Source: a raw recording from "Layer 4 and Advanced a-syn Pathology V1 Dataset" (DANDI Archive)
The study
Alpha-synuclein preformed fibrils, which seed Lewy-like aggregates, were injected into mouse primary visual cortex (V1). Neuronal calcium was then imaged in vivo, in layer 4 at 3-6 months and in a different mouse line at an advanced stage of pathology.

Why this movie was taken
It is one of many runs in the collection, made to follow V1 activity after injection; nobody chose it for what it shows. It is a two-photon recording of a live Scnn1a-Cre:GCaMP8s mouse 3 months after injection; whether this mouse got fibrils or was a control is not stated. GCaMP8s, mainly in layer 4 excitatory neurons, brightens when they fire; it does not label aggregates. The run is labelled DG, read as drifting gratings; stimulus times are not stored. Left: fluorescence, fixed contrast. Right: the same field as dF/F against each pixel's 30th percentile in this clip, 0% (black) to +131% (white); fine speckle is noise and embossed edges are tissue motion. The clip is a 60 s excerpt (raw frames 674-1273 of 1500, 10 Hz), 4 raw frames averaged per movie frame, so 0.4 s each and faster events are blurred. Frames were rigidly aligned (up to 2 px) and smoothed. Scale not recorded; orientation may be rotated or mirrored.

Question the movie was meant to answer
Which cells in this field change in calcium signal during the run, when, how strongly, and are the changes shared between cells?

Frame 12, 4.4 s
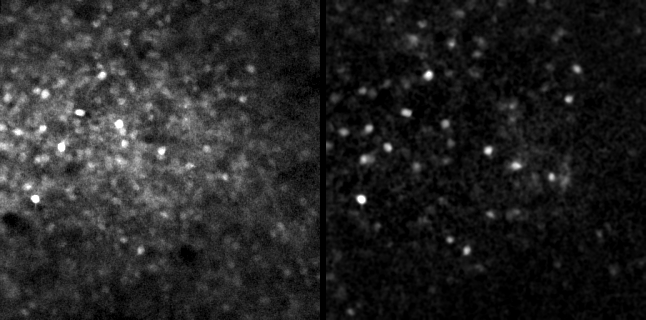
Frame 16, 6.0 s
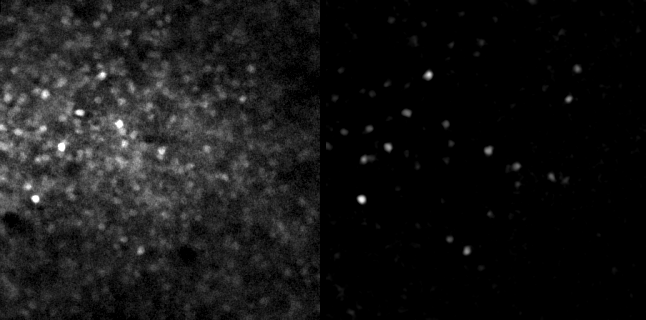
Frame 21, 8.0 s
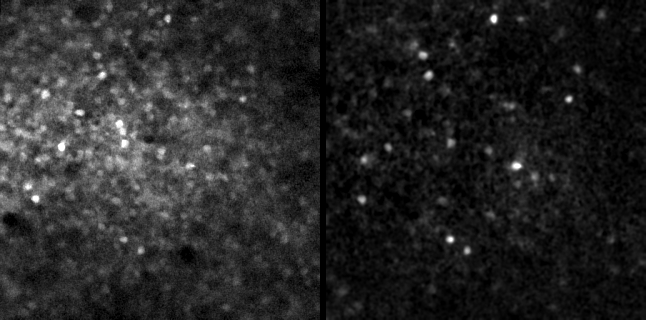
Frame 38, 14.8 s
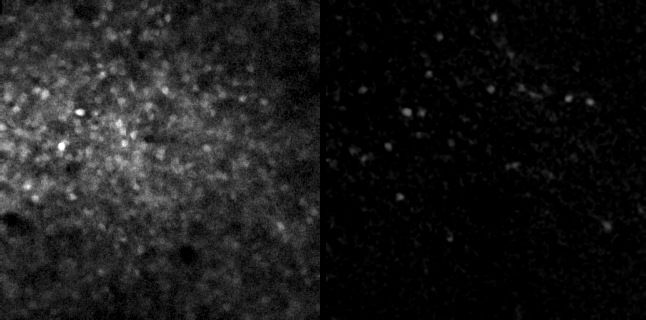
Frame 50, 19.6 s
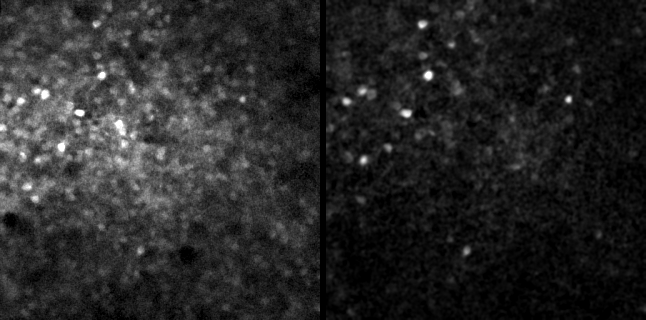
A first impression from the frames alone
The oval soma's small neighbour appears in quiet periods and goes dark when the oval cell peaks. Seen in frames: a dark spot lies immediately beside the oval soma at 3.2 and 27.2 s, when the oval cell is at its ceiling and other cells are active. A small soma stands out at about the same place during lulls at 14.8, 31.6-34.0 and 57.6-58.0 s, and by 34.0 s it is clearer than the oval cell. It is absent in the lulls at 6.0 and 22.0 s and was not dark at every oval peak (28.8 s), so the relation is partial. Inference: the cell may fire preferentially in low-drive periods or be suppressed when its neighbour or the network is active. Alternatively, small depth shifts may bring it into focus in some lulls. Its reappearance at 57.6 s also means that at least one position is active on both sides of the 34-37 s exchange.

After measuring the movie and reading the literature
A small neuron active in some quiet moments
A small neuron near a bright one in mouse visual cortex switches on and off, and in the second half of this minute it tends to be brighter when the field is dimmer, but not in the first half, and one minute from one cell cannot show whether it prefers quiet or opposes its neighbour.

First, what counts against the idea. The small cell was on in 4 of 10 dips of the field's brightness and 3 of 9 peaks. Before 28 s it was silent in all 5 dips and all 5 peaks. The needed tests, on the other 900 raw frames, a z-stack and the same cell in other runs, could not be made; two other runs of this mouse did not register.

The soma is real. In fluorescence it reaches 1.6-1.8 times its surroundings at 14.8, 31.6-34 and 57.6-58 s, and sinks to or near their level at 3.2, 6, 22 and 27.2 s. It does not touch the oval cell: the centres are 15 px apart with a steady dark gap between. The 'dark spot' lies over that gap and the soma's near edge. I infer a silent cell seen while the field brightens, exaggerated by the in-clip baseline.

Does it prefer quiet? From 28 s, yes as a correlation: r = -0.59 with the field after clean neuropil subtraction, lowest of 185 cells, and -0.34 with none. Depth and sharpness proxies do not remove it. But the 0-28 s value is -0.17, or +0.27 with no subtraction. Picking the extreme of 185 cells gives this by chance in 32% of shifts (3% only at full subtraction). In the stillest frames after 28 s it is -0.14. No other movie of five had an excess of such cells.

Does it oppose the oval cell? The slow opposition (-0.48) is a trend: detrended it is -0.10, p 0.31. It fits a field-wide exchange in which 83 of 228 candidate cells rose and 84 fell. Changes over 1.2 s after 28 s do oppose (-0.27 raw, -0.41 subtracted, lowest of 185), and it rose in 6 of 7 oval falls. It fell in only 4 of 8 oval rises, and the effect is gone by 2 s. The lags were scanned, 18% of oval samples are clipped, and the two were raised together at four times. Suppression is neither shown nor excluded.

Focus remains possible for the 57 s event, where local structure changed most; the 14-16 s event occurs in a surround that matches a silent lull as well as two silent lulls match.

I favour, at about even odds, two neighbours on different schedules. Diverse neighbouring tuning in layer 2/3 and cell-specific state coupling in V1 are known. Stimulus, behaviour and injection status are missing, so cause is untested and nothing bears on synuclein. The claim covers one cell in one movie.

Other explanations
1. Prefers low drive, at least in one state (about 0.25). For: r -0.59 at 28-60 s, robust to removal of the oval (-0.59) or a depth and sharpness proxy (-0.59); P(on) 0.68/0.42/0.36 for low/mid/high field. Against: 0 of 5 early troughs; on at 3 of 4 late peaks; stillest frames +0.10 overall and -0.14 after 28 s; corrected p 0.32.
2. Suppressed by, or in competition with, the oval cell or its ensemble (about 0.08). For: 1.2 s change correlation and 6 of 7 oval falls; r -0.74 in still frames. Against: fell in only 4 of 8 rises, effect gone by 2.0 s, grows with the neuropil coefficient; co-active episodes and 10 s high-pass -0.003. The lags were scanned, so p values are optimistic.
3. Depth or motion (about 0.12). For: background drift E-L 0.965 against odd-even 0.991-0.995; spot-drift r 0.53; on-minus-off local structure 0.983 against 0.998; 57 s match only 0.93-0.94; motion correlation 0.57-0.60 on one index. Against: 14-16 s on against 21.6 s off 0.965, equal to off-off 0.965; after 28 s drift r only -0.13, sharpness -0.01; second motion index no better than the field maximum from 33% of shifts.
4. Subtraction artefact as sole cause (about 0.03). My first annuli could include the oval's edge (54 of 500 px), which inflates opposition; the clean annulus still follows the oval (0.42-0.50). Against: raw traces keep the sign after 28 s, and the events are visible raw.

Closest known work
PMC5030095 (opened, passages), nearest: V1 layer 2/3 and 4 responses to locomotion depend on cell type and context. Same: layer 4 cells differ in state coupling. Differs: behaviour measured; no quiet-period or neighbour analysis in the passages read.
PMC4974656 (opened, passages): layer 2/3 of V1 in alert mice; tuning similarity falls with distance (constant 38 um), clustering weak, tuning diverse. Same: neighbours can differ. Differs: known stimuli, layer 2/3, no such pair.
PMC8643497 (opened, passages): pair correlations in S1 after fibril seeding, raised during whisking. Differs: group averages, another area.
PMC5519560 (opened, passages): coherent grating-driven neuropil in V1 layer 2/3; relevant to subtraction.
PMC7318612 (not opened, abstract): z-motion correction.
Left as new: nothing established; only one cell's second-half opposition, unreplicated.

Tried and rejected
My first reading, that neither relation exists, was too strong and is withdrawn after within-epoch tests. Movement-locked neuron: top of 185 on one index, second on another with the field maximum reached by 33% of shifts. Registration edge: residual shifts at most 0.5 px, r 0.19-0.27 with the spot. Saturation: none in the spot, 18% of oval samples clipped, so oval peaks and their fast changes are distorted. Same-cell match in other runs failed. Cannot be run here: z-stack match, non-rigid registration, the other 900 raw frames.
Projection and excerpting: 4-frame averaging blurs order within 0.4 s. The 30th-percentile baseline, taken within the clip, makes a silent cell look dark whenever the field rises. A 60 s excerpt holds one exchange, so slow opposition could arise from where it was cut. The fluorescence panel shows the events themselves, so averaging did not create them.

